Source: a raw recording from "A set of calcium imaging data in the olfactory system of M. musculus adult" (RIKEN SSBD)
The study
Two-photon GCaMP imaging in living adult mice of sensory neuron cell bodies, their axon terminals in olfactory bulb glomeruli, and mitral/tufted cells, comparing activity during nasal airflow (natural breathing, artificial sniffing or continuous flow) and during odors at several dilutions.

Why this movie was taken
It is one trial of a series with valeraldehyde or benzaldehyde under periodic or continuous airflow. Filmed here: olfactory bulb mitral/tufted cells (dendrites in glomeruli, inferred), GCaMP variant not recorded. Valeraldehyde 1:100 and periodic airflow (one artificial sniff per 0.6 s) are inferred, partly from file labels. Stimulus times are not recorded; odor onset near 54 s is inferred from sampled trials of the series. Both panels show the same 509 x 24 µm strip, 0.66 µm per pixel. Top: fluorescence, lightly smoothed, gamma 0.8. Bottom: dF/F against the mean of 47-52 s, blurred by 4 µm: black no change, red +30%, yellow +80%, white +150% or more, blue -25%, cyan -50%. 207 frames, 0.106 s apart, each the mean of 3 scans, cover 47.0-68.8 s of a 76 s recording. No motion or bleaching correction, so movement or drift can mimic signal changes; detector offset is not subtracted. Not chosen for its content; it may be uneventful.

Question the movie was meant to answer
Does fluorescence in this strip change with the airflow cycle or around the inferred odor time, and if so where, when and in which direction?

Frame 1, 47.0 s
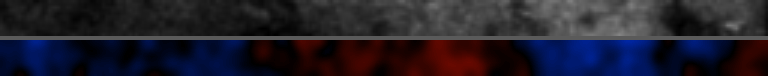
Mitral and tufted cells are the output neurons of the olfactory bulb, and this strip probably crosses several glomeruli where their apical dendrites branch into tufts. Each glomerulus gathers axons from sensory neurons expressing one odorant receptor. Their glutamate depolarises the tufts, calcium enters and GCaMP brightens, while periglomerular and granule cells provide inhibition that can pull calcium below its resting level. From other work, sensory neurons also respond to airflow itself, partly through mechanosensitivity, so each sniff can drive some glomeruli without added odor. This trial probes how the inferred 0.6 s sniff rhythm and later valeraldehyde act on the same dendrites.

The tissue is now in its pre-odor state, and calcium is near baseline but not uniform. A broad, moderately fluorescent domain sits modestly above its own average, while the neighbouring brightest domain and the dim stretch on the other side sit slightly below theirs. Darker gaps flank the brightest domain, perhaps glomerular borders, cell bodies or vessels. Coherent shifts across roughly glomerulus-sized stretches suggest that glomeruli may be at different points of the airflow cycle, but one frame cannot establish a rhythm, and slow drift or tissue movement could give the same pattern.

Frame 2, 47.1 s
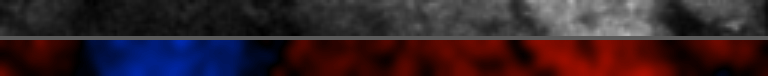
Calcium has probably risen in the mitral/tufted dendrites of the brightest domain, which goes within about 0.1 s from below its own average to clearly above it, and its raw fluorescence rises too. A burst of sensory glutamate after one artificial sniff could do this, since GCaMP can brighten on this timescale. The broad neighbouring domain was already elevated and stays modestly so, so it may lead the brightest one in the cycle.

The dim stretch moves the opposite way, falling further below its average as one coherent block, while the tissue beyond it turns slightly positive. Local inhibition or decay from an earlier sniff could lower calcium there, but GCaMP usually dims more slowly than it brightens. A small shift of the brain with breathing or pulse, moving tissue in and out of focus, therefore remains a serious alternative for both changes. Only recurrence every 0.6 s would tie them to airflow.

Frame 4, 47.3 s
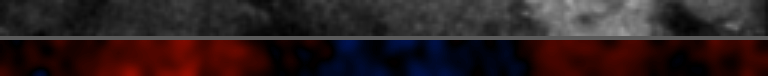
The dendrites of different glomerular territories now seem to peak in turn. The brightest domain keeps rising until 47.2 s, then gives up about half of its rise by 47.3 s, though it stays above its average, while the broad domain beside it slides from slightly above to slightly below its average. The dim stretch stays low through 47.2 s, then turns clearly positive within about 0.1 s, with its raw fluorescence rising too. A staggered sniff response would fit: sensory input from the same airflow could depolarise one set of tufts later than another, or reach them as inhibition fades. The broad domain falling first weakly supports its lead over the brightest one.

The rapid rise suits calcium entry, but so abrupt a fall in the brightest domain is fast for GCaMP decay. The dark spot within it hardly moves, arguing against a large sideways shift, though a change of focus with breathing or pulse remains possible. The dim stretch's reversal makes steady drift or lasting inhibition there unlikely.

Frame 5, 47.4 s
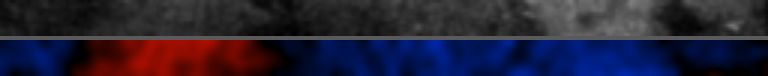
Most of these glomerular territories have now entered a low-calcium phase together, while the formerly dim stretch alone stays high. Within about 0.1 s the brightest domain goes from modestly above its average to clearly below it, and its raw fluorescence drops too. The broad neighbour sinks further, and the tissue at both ends of the strip also turns negative. The dim stretch keeps its gain with a fairly sharp border, as expected if its tufts belong to a glomerulus driven later in the sniff.

Because the reference averages over several sniffs, "below average" may simply be the trough between bursts of sensory input, with calcium being pumped out; active inhibition is not required. Yet a drop this abrupt across several territories at once also suits a breathing- or pulse-linked focus change. The dim stretch's persistence argues against a uniform loss of light, but not against tilt or uneven movement. Whether each territory returns to the same phase about 0.6 s later is the test.

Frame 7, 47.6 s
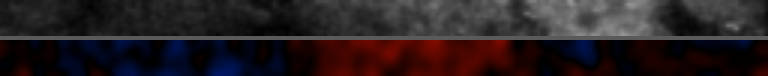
The glomerular territories have probably begun another sniff cycle, with tufts in the broad domain taking up calcium first. That domain climbs from below its average to near it by 47.5 s and clearly above it by 47.6 s. Meanwhile the brightest domain reaches its deepest trough at 47.5 s, then rebounds almost to baseline, so the broad domain again leads. The late-driven dim stretch declines in two steps to slightly below its average, a more gradual fall that suits calcium clearance and GCaMP decay.

The arrangement now resembles that at 47.0 s, about 0.6 s earlier: broad domain up, brightest and dim stretches slightly down. This first return to phase supports airflow-locked input reaching different glomeruli at different delays. One repeat is weak evidence, however, and the brightest domain's abrupt dip and rebound could still include focus movement, especially if breathing has a similar period. If the cycle holds, the brightest domain should rise next, then the dim stretch.

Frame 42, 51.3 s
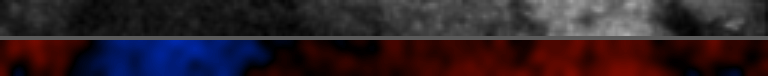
The mitral/tufted dendrites are still cycling with the presumed sniff rhythm, and no lasting calcium change has built up before the inferred odor time. From 50.7 s to now, about 0.6 s, activity repeats the earlier order: the broad domain rises, then the brightest domain together with the tissue beyond the dim stretch, then the dim stretch, which peaks near 51.0 s while its neighbours are low. The current state, with the brightest domain up and the dim stretch down, matches 50.7 s and the rise predicted at 47.6 s.

Staggered sensory input probably sets these phases, perhaps sharpened by inhibition between glomeruli. Because the cycle is continuous and airflow times are unknown, which territory "leads" is arbitrary. The brightest domain falls over about 0.3 s to its trough at 51.1 s, so the earlier concern that its decline was too abrupt for GCaMP weakens. Stable fine landmarks and opposite phases disfavour uniform movement, but not periodic tilt.

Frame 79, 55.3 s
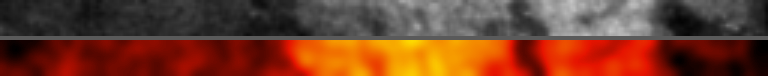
The mitral/tufted dendrites have moved from weak airflow-locked cycling to a much larger response, probably to valeraldehyde, close to its inferred onset. At 54.6 s the tissue still holds the familiar phase, with the dim stretch slightly raised and its neighbours low. By 54.7 s the broad and brightest domains are surging together, and by 54.9 s they average roughly +135% and +100%, with parts of the broad domain at or above +150%.

Strong sensory glutamate release on one odor-laden sniff would explain the abrupt rise. The dim stretch responds less and begins to climb about 0.1 s after the strong responders, yet peaks with them near 54.9 s at roughly +45%. The tissue beyond the brightest domain also starts later and peaks near 55.0 s at roughly +30%. Weaker or delayed drive would fit, though scattered light could contribute. The border between the dim and broad domains stays sharp, as expected for separate glomeruli, and dark landmarks hold still, so movement is an unlikely cause.

Calcium then falls more slowly than it rose, yet by 55.3 s both strong responders remain well above baseline, at roughly +55% and +35%. Clearance therefore seems incomplete as the next sniff approaches, and further odor input could build on it.

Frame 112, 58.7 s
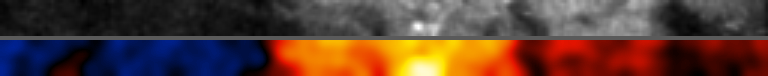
The mitral/tufted dendrites now respond to each sniff with odor-driven bursts riding on territory-specific baselines. Within one cycle, the broad and brightest domains surge together between 58.3 and 58.4 s, peak near 58.5 s at roughly +125% and +80%, then fall. Between bursts the broad domain's tufts stay about 40% above baseline, probably because input returns before calcium clears, whereas the brightest domain nearly resets. Weaker drive or stronger inhibition could explain that difference. Both domains bottomed out higher after the first burst, near +55% and +35%, so calcium is not accumulating; sensory adaptation or growing inhibition probably trims it.

A structure about 8-10 µm across within the broad domain has emerged over these bursts and now stays near +100% even at the trough. It may be a juxtaglomerular cell body or thick dendrite accumulating calcium.

The dim stretch has lost its early odor rise and now averages about 5-10% below baseline, still cycling weakly: it climbs to slightly above baseline at 58.3 s, before its neighbours surge. The tissue beyond it has almost lost its sniff rhythm and is slipping below baseline. Inhibition recruited by the active glomeruli is plausible for both, although reduced sensory drive or local focus drift could also lower them; bleaching alone would not explain opposite baseline shifts.

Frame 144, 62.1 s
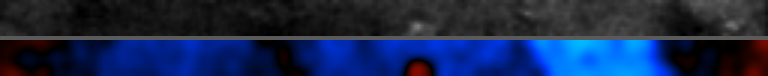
The mitral/tufted dendrites that responded most strongly have gone from odor bursts to deep suppression, probably because valeraldehyde has ended (its offset time is not recorded). Bursts continue about every 0.6 s until a last peak near 60.3 s; the next never comes, and both domains fall below their pre-odor average by about 61 s. The brightest domain now sits about 35-40% below, deeper than its usual pre-odor troughs of about 20%, and the broad domain about 15% below, and neither shows more than a faint sniff ripple over the last 0.6 s. Sensory adaptation, transmitter depletion or lingering inhibition could silence these tufts, and so remove the airflow-driven calcium present before odor. The small structure in the broad domain still holds about +10%, having decayed with a time constant near 0.5 s against about 0.2 s in the surrounding tufts, as slower clearance or lingering firing would produce.

Airflow probably continues, because the dim tissue still cycles. The dim stretch rises to about baseline at 61.7-61.8 s while the tissue beyond it is lowest, about 20% down, then falls as that far tissue recovers by 62.1 s. They were opposite before odor too, so the far tissue probably belongs to a separate glomerular territory. Landmarks remain in place and the tissue beyond the brightest domain stays near baseline, which argues against bleaching alone, though uneven focus drift could contribute.

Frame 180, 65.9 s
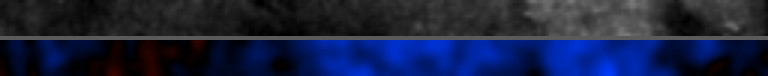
The mitral/tufted dendrites are recovering from post-odor suppression at different rates. Airflow-locked activity has returned to the brightest domain, starting from small ripples near 62.7 s and growing over successive sniffs. In the latest cycle its tufts sink to about 30% below pre-odor average at 65.5 s, rise to about average by 65.7-65.8 s, then fall to roughly 15-20% below by 65.9 s. Sniff-driven glutamate is probably exciting them again as adaptation or inhibition fades, but their cycle still runs low. The broad domain stays about 8-16% down and its rhythm, though detectable, has regained only about a third of its pre-odor size against about two thirds in the brightest domain, so it had the larger odor response yet recovers its cycling later.

Such rapid swings in fluorescence rule out bleaching as the main cause of the brightest domain's loss. The small structure has lost its excess calcium, returning to its pre-odor level by about 62.7 s and close to its surroundings by now.

The tissue beyond the dim stretch peaks near 65.6-65.7 s, just when the dim stretch is lowest, which strengthens the case for two glomerular territories. Periodic tilt could still contribute, but landmarks hold still.

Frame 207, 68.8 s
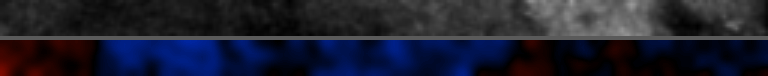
The mitral/tufted dendrites are regaining their airflow rhythm, but not evenly across glomeruli. Tufts in the brightest domain now swing from slightly above their pre-odor average at 68.2 s to nearly 30% below at 68.5 s, and are back near or just above average by 68.7 s. The roughly 0.3 s fall and faster rise suit calcium clearance followed by a new burst of sensory glutamate. Their rhythm has regained about four fifths of its pre-odor size, although its peaks still fall short. The tissue beyond the dim stretch cycles almost in step, averaging about +10% at its peaks, while the dim stretch peaks near 68.4 s as they sink, further supporting two territories.

The broad domain is only 5-12% down, shallower than at 65.9 s, and cycles at about half its pre-odor size. Its strong odor drive may have left its sensory input adapted or its tufts inhibited, though slow focus drift could add to the deficit. The dim stretch, which responded only briefly, also still averages about 8% low.

Both ends of the strip rising while the dim stretch falls argues against simple tilt, though not uneven deformation. Airflow-locked cycling thus outlasts the inferred odor, with recovery incomplete here.

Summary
Mitral and tufted cells receive sensory glutamate in their glomerular tufts. Calcium entry brightens GCaMP, while clearance and local inhibition dim it. From 47.0 to 54.6 s, neighbouring territories cycle weakly about every 0.6 s with different phases: the broad domain leads the brightest one by about 0.1 s, and the dim stretch is high at 47.4 s, when its neighbours are low; the reverse holds at 51.3 s. Sniff-driven input reaching each glomerulus with its own delay, shaped by inhibition, probably explains this.

At about 54.7 s, the broad and brightest domains surge, probably to valeraldehyde. Ten bursts about 0.6 s apart follow, the last peaking near 60.3 s, and both domains are below their pre-odor average by about 61 s. The dim stretch rises briefly but averages slightly below baseline by 58.7 s, when the tissue beyond it has nearly lost its rhythm.

By 62.1 s, the brightest domain has fallen about 35-40% below its pre-odor average and almost lost its rhythm. Its cycling returns from about 62.7 s and regains about four fifths of its size by 68.8 s, while the broad domain stays 5-12% low and cycles at about half size.

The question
Yes, fluorescence changes with both, although stimulus times are not recorded. Around the inferred odor time the broad and brightest domains rise abruptly at 54.6-54.9 s, to roughly +135% and +100%, and burst until 60.3 s. The dim stretch drifts down slightly (58.7 s), and suppression follows in the strong responders (62.1 s).

A rhythm of about 0.6 s is also clear before, during and after odor, with nearly opposite phases in different territories (47.4 and 51.3 s; 68.2-68.8 s). In two companion valeraldehyde trials of closely matching strips under continuous airflow, the pre-odor rhythm is absent: about 1% or less of baseline at this period in the brightest domain, against about ±19% here. A second periodic trial repeats it. This ties the baseline rhythm to pulsed airflow, though without an airflow trace its absolute phase stays unknown. The 0.6 s bursts during odor persist under continuous airflow, so odor pulsing alone can produce them. Landmarks move by about 0.1 µm or less with the cycle, so sideways movement is not the cause, although focus changes driven by the airflow pulses are not fully excluded.

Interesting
1. Post-odor suppression does not scale with the odor response. The brightest domain responds less than the broad one yet falls further and regains its cycling sooner; the second periodic trial repeats the depths. Detector offset understates percentages in dim tissue, but removing the largest plausible offset keeps this order. Under continuous airflow the brightest domain dips only about 21-24%, against about 38% here, so part of the loss is probably airflow-driven calcium that stops arriving. I am confident of the difference, less of its cause. In other work, habituation after a 30 s odor reflected reduced sensory input (PMC4585128), but this odor is shorter. Imaging sensory terminals and mitral/tufted dendrites together, with and without GABA receptor block, would separate these.

2. The dim tissue probably contains two territories: the far tissue peaks when the dim stretch is lowest (65.6-65.7 s), and the phase jumps by over 100 degrees within about 20 µm, before and after odor. Opposite phases could reflect different input delays, mutual inhibition or different proportions of mitral and tufted cells, whose sniff-locking diverges in other work (PMC7378796). I am fairly confident of the two territories. Shifting sniff timing, mapping glomerular borders with a sensory-axon label and imaging neighbouring planes would test this and exclude tilt.

3. A structure about 8-10 µm across in the broad domain stays near +100% between bursts at 58.7 s, then decays with a time constant near 0.5 s, against about 0.2 s around it, and reaches its pre-odor level by about 62.7 s. It may be a cell body or thick dendrite integrating calcium over several sniffs. The slower decay, repeated in the second periodic trial, is clear; the identity is a guess. Volume imaging and electrical recording could distinguish prolonged firing from slow clearance.

